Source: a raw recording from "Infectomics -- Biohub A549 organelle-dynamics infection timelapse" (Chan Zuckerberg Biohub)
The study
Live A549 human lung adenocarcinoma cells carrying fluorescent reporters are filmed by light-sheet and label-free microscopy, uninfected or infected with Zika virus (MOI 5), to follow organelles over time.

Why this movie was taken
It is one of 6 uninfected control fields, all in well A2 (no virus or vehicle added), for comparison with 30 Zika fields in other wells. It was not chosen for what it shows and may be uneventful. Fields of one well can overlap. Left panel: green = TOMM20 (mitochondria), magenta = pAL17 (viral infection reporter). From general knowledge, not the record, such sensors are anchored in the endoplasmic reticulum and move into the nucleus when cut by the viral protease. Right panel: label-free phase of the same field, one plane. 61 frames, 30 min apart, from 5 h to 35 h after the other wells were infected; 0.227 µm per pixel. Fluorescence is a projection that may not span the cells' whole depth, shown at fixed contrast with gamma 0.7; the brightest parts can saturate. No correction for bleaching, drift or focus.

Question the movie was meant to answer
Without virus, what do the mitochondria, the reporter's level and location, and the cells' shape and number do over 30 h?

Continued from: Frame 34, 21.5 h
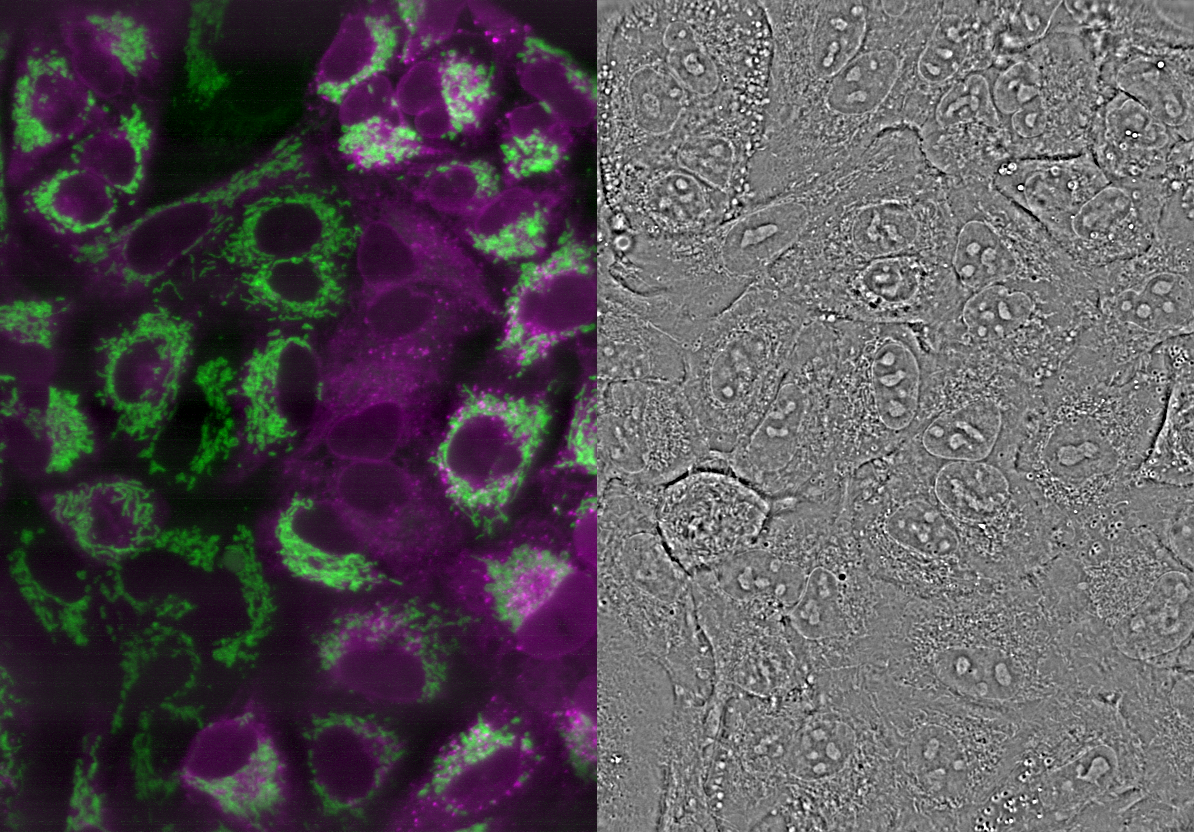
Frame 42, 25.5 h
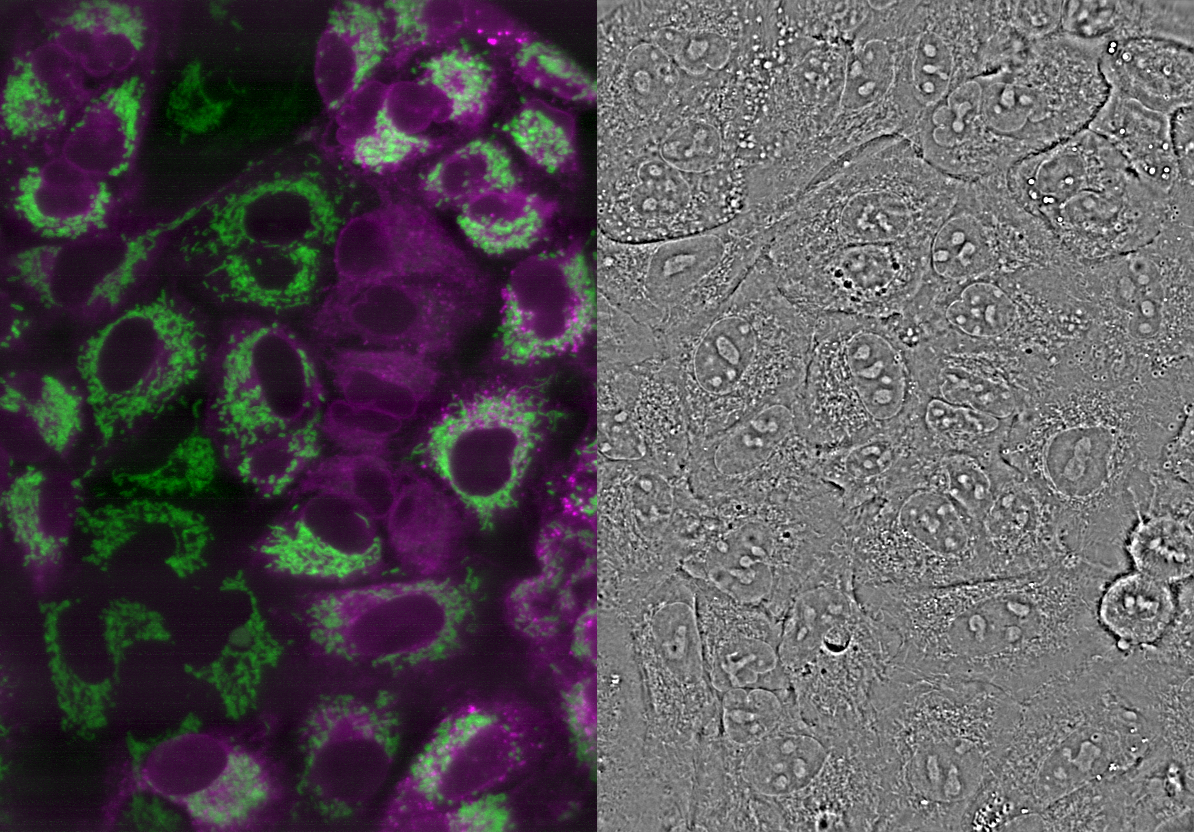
The pAL17-rich lineage has re-entered mitosis, extending the chain from four cells to six. The lowest cell rounded around a sensor-poor core at 22.5 h and had become two small nuclei by 23.0 h. Its upper neighbour drew up onto retraction fibres around a sensor-poor core at 23.5 h, divided by 24.0 h, and had flattened, rimmed daughter nuclei by 25.0 h. If these two are the sisters born at 6.5 h, they divided about an hour apart after roughly 16 to 17 h, so they may still share cell-cycle timing. The upper two cells, probably born at 10.5 h, have not followed. The transient brightening in the rounded cell again fits thickness, and no lasting nuclear sensor build-up follows.

The rounded lower-left cell divided by 22.0 h, confirming mitosis; one daughter then crawled about 32 µm to settle against a mitochondria-rich neighbour. At the right edge, two blebbing balls with dim, scattered mitochondria appeared after 25.0 h, probably new daughters, though two cells rounding together is possible. The two-nuclei cell remains undivided, with vesicles or droplets more conspicuous around its lower nucleus.

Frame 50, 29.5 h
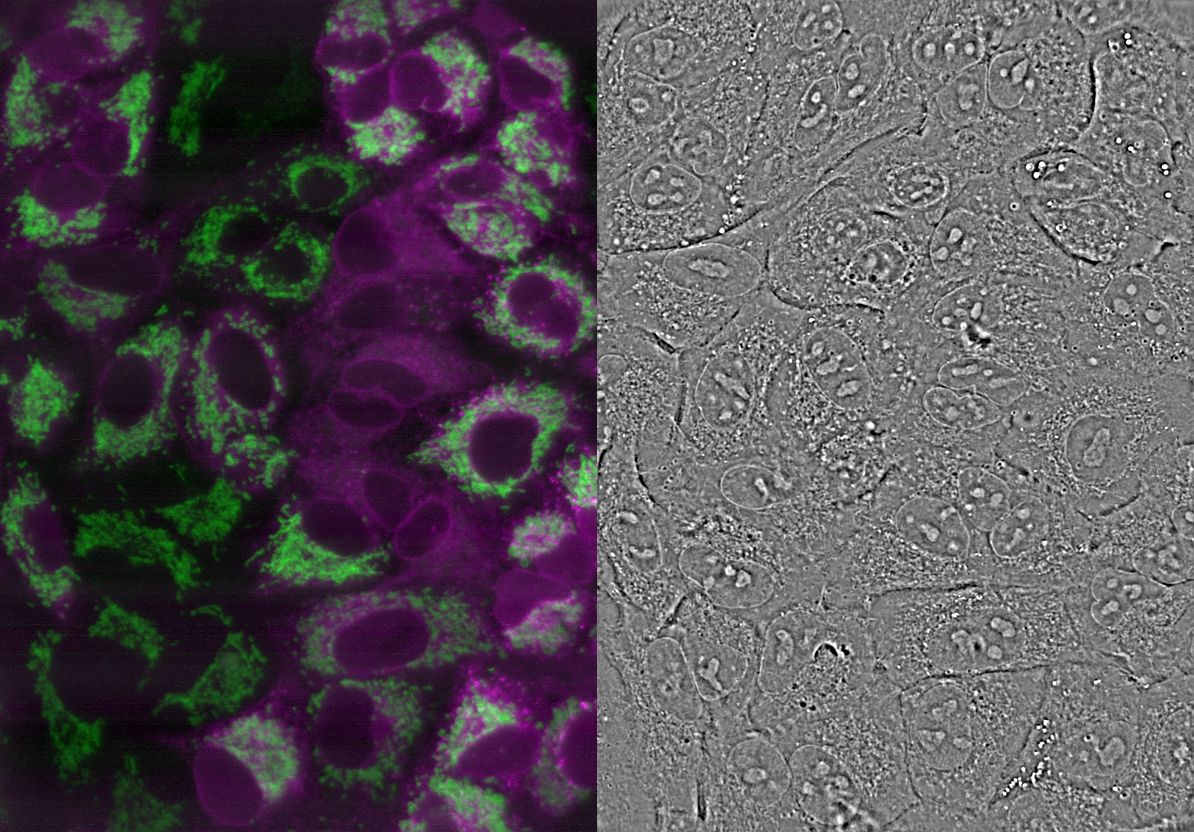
The long-watched two-nuclei cell was probably two overlapping cells after all, because only one of its nuclei has divided. Both nuclei were intact at 26.0 h. By 27.0 h two blebbing daughters lay above the vesicle-ringed lower nucleus, which kept its mitochondria and vesicles, and by 27.5 h three mitochondrial rings were present. Nuclei sharing one cytoplasm usually enter mitosis together, so this favours the 12.5 h reading over true binucleation, although an unobserved early step cannot be excluded.

The two balls at the right edge were indeed newborn daughters. They flattened within 30 min, their mitochondria regathering in compact clusters, and pAL17 filled their nuclei. At least the lower nucleus is still strongly filled about 3.5 h later, showing that lasting nuclear sensor occurs without virus.

The six pAL17-rich cells remain in interphase, the newest flattening and dimming around rimmed nuclei. Mitochondria elsewhere stay threadlike, without signs of widespread stress.

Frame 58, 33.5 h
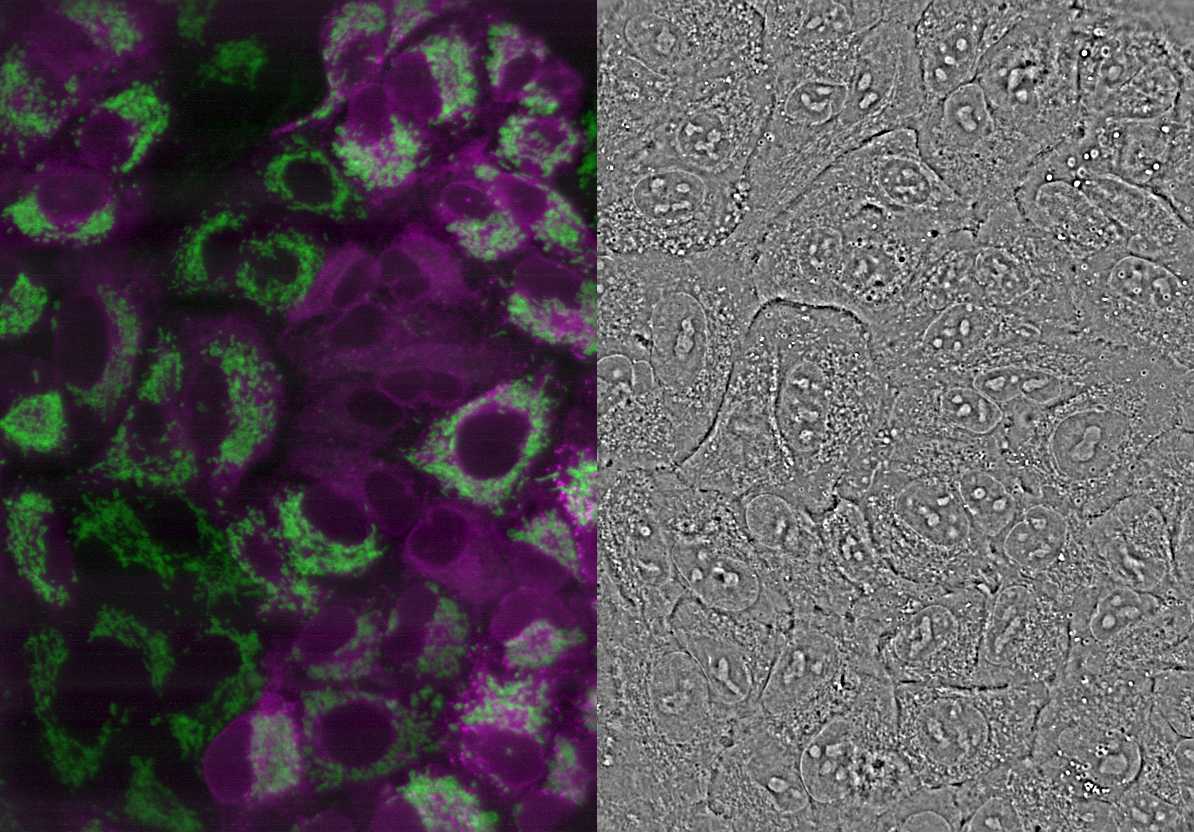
The sheet is still proliferating, with three more divisions. The uppermost pAL17-rich cell was in interphase at 32.0 h and round over a metaphase plate at 32.5 h. By 33.0 h it held two small nuclei side by side in brighter cytoplasm, and by 33.5 h these are separating, making seven cells in that chain. If it was born at 10.5 h, its cycle took about 22 h, against 16 to 17 h in its relatives, so timing varies even within one lineage. Sensor remains mainly outside the new nuclei. In the lower centre, the large cell with a sensor-filled nucleus was rounding at 32.0 h; it has given two flattened daughters, each with its own mitochondria. At the upper right, a cell in the crowded cluster was also round over a plate at 32.5 h, and two small nuclei with separate mitochondria now lie in its place.

Interphase cells keep remodelling. One cell at left centre shifted its mitochondria from around the nucleus to a crescent along one flank, and its left neighbour did much the same, probably as motors, cell shape and migration repositioned the organelles. A smaller cell crawled about 22 µm to press against a mitochondria-rich neighbour. The mitochondria stay threadlike, without widespread collapse or fragmentation.

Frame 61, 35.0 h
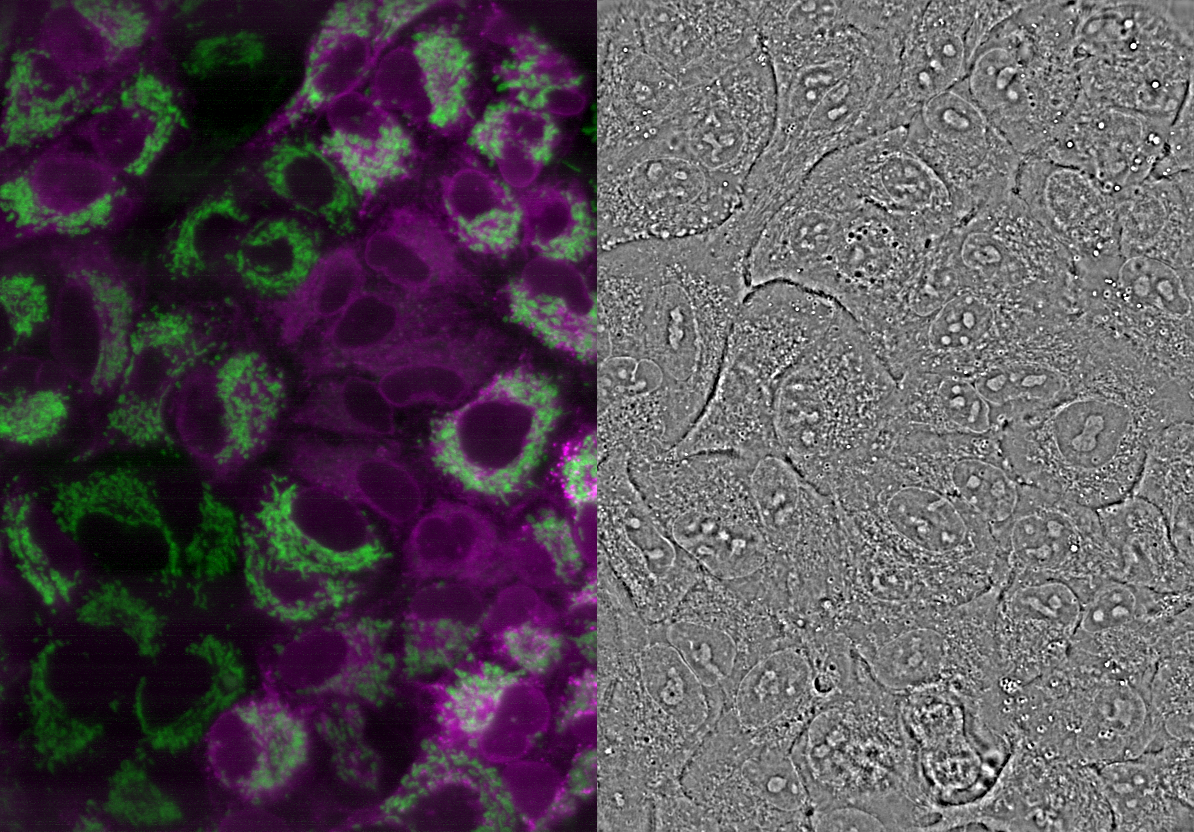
The sheet ends the movie still dividing. In the lower centre, a cell went from an intact nucleus at 33.5 h to a two-lobed, blebbing pair at 35.0 h. At 34.0 h the sensor had left its nuclear region, which had darkened below its interphase level, and a branched pAL17 strand crossed it. By 34.5 h it was a ball with scattered, dim mitochondria around a dark core, probably condensed chromosomes. The same abrupt darkening with a strand came before the division at 8.5–9.0 h. It probably shows envelope opening, with ER or envelope membrane reaching between condensing chromosomes. The lobes still touch, so abscission may be unfinished, and how mitochondria were shared is unclear.

The newest pAL17-rich daughters have flattened around separate, rimmed nuclei. At left centre, mitochondria have gathered into an arc around a nucleus.

Over 30 h without virus, mitochondria stayed mostly threadlike, changing mainly with mitosis and migration. pAL17 dimmed across the field, most visibly in its richest lineage, which showed no lasting nuclear accumulation, while other cells carried nuclear sensor, so nuclear signal alone cannot report infection.

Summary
This A549 sheet stayed adherent and kept growing without virus, cells moving between a spread interphase form and a brief rounded mitotic form. In interphase, TOMM20 showed threadlike mitochondria around or beside the nucleus, repositioned as cells crawled and changed shape. At mitosis, cells rounded onto retraction fibres and mitochondria loosened or scattered; daughters usually inherited a share and respread within about 0.5 to 2 h. Divisions recurred from about 6.0 h to 35.0 h, with a quieter stretch at 15.0–17.5 h. An apparently binucleate cell rounded at 7.0 h and split three ways by 7.5 h. One pAL17-rich lineage grew from two cells to four by 10.5 h, six by 24.0 h and seven by 33.5 h. The nucleus emptied of sensor around condensing chromosomes and refilled after division to differing degrees, as expected if envelope breakdown and reassembly control its access. By 35.0 h the sheet was more crowded, with no widespread death.

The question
The movie answers this partly. Mitochondria remained mainly threadlike, without lasting widespread fragmentation (5.0, 11.5, 21.5 and 35.0 h). pAL17 dimmed across the whole field, by about 45% and mostly before 18 h, and its puncta became sparse; two other uninfected fields of this well lost about 40%. The fall is therefore general rather than private to the richest lineage. Bleaching would explain it, but turnover, dilution and spreading cannot be separated. Sensor location varied between cells: nuclei of the rich lineage stayed darker than the cytoplasm with a bright rim, while others held sensor from the start, some for hours (11.5 and 26.0–29.5 h). Cells flattened, migrated and rounded for division, and their number rose, although crossings of the field edge prevent an exact count. In one Zika field of the same plate, many nuclei outshone a nearly empty cytoplasm by 15 h, so contrast between nucleus and cytoplasm should separate infection better than nuclear signal alone.

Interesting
First, the three-way division at 7.5 h probably reflects a multipolar spindle carrying chromosomes from two nuclei. I am fairly confident of three bodies, less so of complete separation; all survived through at least 10.5 h. Labelling chromatin and centrosomes, with faster volumetric imaging, would test spindle polarity, chromosome shares and later fate.

Second, a pAL17 strand crossed the nuclear region at 8.0 and 34.0 h, just as the sensor left the nucleus and within an hour or so of division. It may be ER or envelope membrane reaching between condensing chromosomes. Confidence is moderate, with only two cases, and a lasting line in another nucleus, present from 5.0 to 12.5 h, shows that ordinary folds can look alike. A lamin and chromatin marker, filmed every minute or two, would establish timing and identity.

Third, a cell round from 6.5 h, without a visible furrow, lost fluorescence by 10.0 h, blebbed at 15.0 h and may have respread at 17.5 h. It could be prolonged mitotic arrest with slippage, or reversible detachment. Confidence is low because its identity is uncertain, with other cells moving at the field edge; chromatin and cyclin B1 reporters with deeper imaging would distinguish these.

